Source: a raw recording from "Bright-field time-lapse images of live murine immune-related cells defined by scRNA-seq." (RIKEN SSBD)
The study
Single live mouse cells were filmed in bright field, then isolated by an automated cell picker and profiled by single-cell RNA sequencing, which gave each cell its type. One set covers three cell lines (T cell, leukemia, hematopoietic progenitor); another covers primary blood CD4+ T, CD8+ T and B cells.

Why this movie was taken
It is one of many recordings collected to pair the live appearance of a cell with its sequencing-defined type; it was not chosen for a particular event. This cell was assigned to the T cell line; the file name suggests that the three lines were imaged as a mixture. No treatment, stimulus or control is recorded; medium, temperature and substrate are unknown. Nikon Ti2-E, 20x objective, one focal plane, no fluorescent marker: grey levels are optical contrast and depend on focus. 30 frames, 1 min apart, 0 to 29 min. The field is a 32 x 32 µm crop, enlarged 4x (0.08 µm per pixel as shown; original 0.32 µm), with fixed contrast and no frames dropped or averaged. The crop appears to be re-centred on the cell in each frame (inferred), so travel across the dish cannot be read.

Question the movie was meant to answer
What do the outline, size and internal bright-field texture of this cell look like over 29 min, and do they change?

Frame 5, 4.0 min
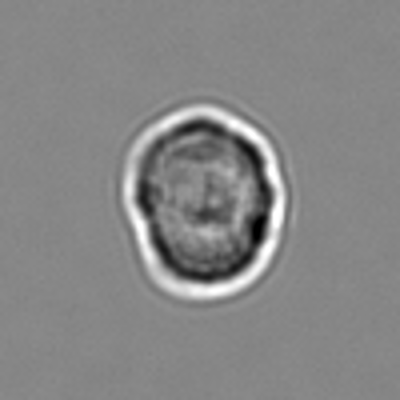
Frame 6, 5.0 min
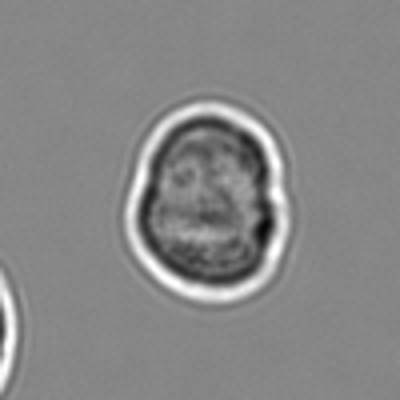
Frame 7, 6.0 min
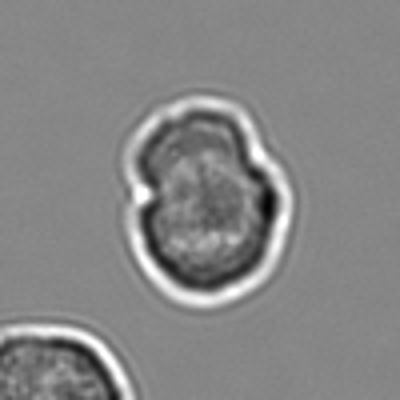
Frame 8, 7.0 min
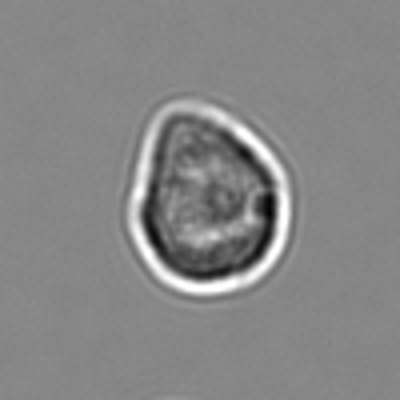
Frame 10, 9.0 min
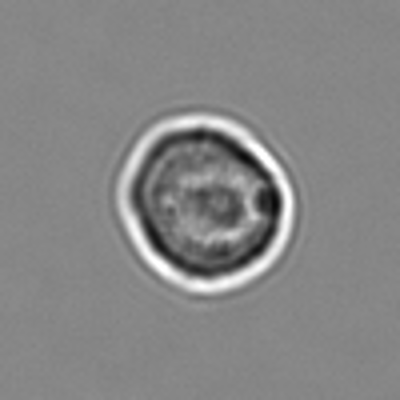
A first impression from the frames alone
Mid-cell constriction appears to climb to the upper pole and end as a polar lobe, three times. Seen: indentations lie on the flanks at 4-6 min, shoulders set off a polar cap at 8 min, and the outline is nearly round at 9 min. A waist at 14-15 min is followed by a polar lobe at 16 min and a smooth oval at 17 min. A mid-flank dip at 23 min and a higher cleft at 24 min are followed by dents beside the upper pole at 26 min and a dome at 27 min. The order is the same each time: waist, polar lobe, smooth pole. My notes read these as unrelated contractions. Known: constrictions that travel along the cell are described in amoeboid leukocytes and can help drive movement without strong adhesion. Inference: a band of actomyosin contraction may travel, or be relaid stepwise, toward one pole. Against it, the constriction is lost at 7 and 25 min in two of the three sequences, and a lobe also forms at 29 min without a clear preceding waist.

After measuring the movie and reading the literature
Side dents drift toward one pole, cell stays
In one mouse T-line cell, side dents tended to reappear nearer the same end one to two minutes later while the cell stayed almost in place; no continuous travelling band was shown, and five other cells showed no such bias.

The test that would decide this, imaging every few seconds with actin and myosin labelled, cannot be run on this file. The most direct test that could be run, linking dents from minute to minute, came out against a continuous climb: 17 steps up, 14 down, p=0.29.

The shapes themselves are real. This rounded mouse T-line cell forms a deep two-sided waist at 6 min, shallower side dents at 14-15 and 23-24 min, and shoulders around an upper lobe at 8, 16 and 26 min. In 3 of 3 selected episodes the left dents end higher than they began, but one sequence reverses at 5-6 min and another is interrupted by a nearly round outline at 25 min. The right flank follows in only 2 of 3. A polar shoulder at 29 min has no waist before it.

The whole outline gives a more positive answer. Inward regions recur nearer the top one and two minutes later more than the reverse (p=0.006, and 0 of 1000 surrogates). This holds with the pole left free, without the first episode, with a second outline method and after rotation correction. It is gone at three minutes, weakens to p=0.07-0.11 without low-order shape modes, and is not seen on both flanks at the same lag. None of 5 other movies shows it, although the test recovers planted travelling dents only 56 times in 100. The supported claim is therefore narrow: a short-lived polar bias in 1 of 6 movies, found after the episodes had been chosen.

Does it move the cell? A faint background pattern reveals the crop's position. The cell stays within about 2.3 um over 15 min, while the same measure follows a progenitor cell moving several micrometres per minute. The dents are not an effective swimming stroke here.

The likeliest account is repeated cortical contraction with dents relaxing or being re-laid nearer one pole. Actomyosin and cortical polarity are inferred. In-plane rotation cannot raise both flanks, though it may add to the third episode; out-of-plane tilt is not excluded in a single plane. Re-centring is an unlikely cause, but 1-min sampling can join unrelated dents into apparent travel. Division is excluded by rapid recovery, and a neighbour appears only at 5-7 min.

The record reports no shape analysis. The nearest opened paper shows stochastic actomyosin waves squeezing and bulging insect fat body cells that swim; mouse blastomeres carry travelling contraction waves. What remains as new is at most the same kind of behaviour, pole-biased and without travel, in one T-line cell.

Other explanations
1. A continuous travelling band. For: left-flank end positions in 3 of 3 episodes; free-pole bias. Against: dents lost at 7 and 25 min, reversal at 5-6 min, right flank in episode 3, linking p=0.29, high modes p=0.07-0.11. About 15%; cannot be tested at 1-min sampling.
2. Independent contractions whose order was picked by eye. For: 17 up/14 down, 0 of 5 other movies, post hoc episodes, several tests uncorrected. Against: surrogate and free-pole tests at 1-2 min. About 20%.
3. Rotation or tilt. In-plane: the dark body drifts counter-clockwise to about 17 min, then clockwise; rotation cannot raise both flanks and body-frame correction keeps the bias, but clockwise turning may add to the left climb of episode 3. Out-of-plane tilt is untested. About 10%.
4. An effective swimming stroke: cell stays within about 2.3 um per 15 min; medium and adhesion unknown. Under 5%.
5. Division or a neighbour: waists recover within 1-3 min with no daughters; the neighbour is present only at 5-7 min, with a visible gap at 6 min. Under 5%.

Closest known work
Nearest, PMC12148041 (opened): Drosophila fat body cells in fluid form stochastic actomyosin waves that travel to the rear, squeeze the cell centre like a belt and retract bulges; about two waves per 20 min. Same: minute-scale squeezing, bulging and rounding. Differs: giant insect cells with labelled actin that migrate; here one unlabelled T-line cell that stays. It cites Aoun 2020 and O'Neill 2018 (not opened) as finding little role for deformation in lymphocyte and macrophage swimming. Left as new: at most a pole-biased dent sequence in one T-line cell without net travel.
PMC8982894 (opened): contraction waves travel round mouse blastomeres, read from curvature kymographs, period 80-150 s. Differs: embryonic, periodic, not pole-directed.
PMC9395190 (opened): fibroblasts in matrix pinch on both sides of the nucleus, periods about 5-11 min; phase shift needed for motion. Differs: adherent cells in matrix.
PMC4328143 (abstract): contractility fluctuations and stable-bleb polarity. PMC7028084 (abstract): T lymphocytes bleb when Arp2/3 is reduced.

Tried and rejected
Simple halo-threshold masks failed; the first outline could not be used on low-contrast movies. A second mask leaked into low-contrast cells, so its numbers are not used; a closed mask replaced it. Dent linking did not confirm the climb at 1 min. A first background registration may have included the cell's own halo, so it was repeated with larger masks and a moving-cell positive control. Some other5 registrations failed or differed between masks and are not used. Searches for lymphocyte constriction-ring work found nothing relevant.

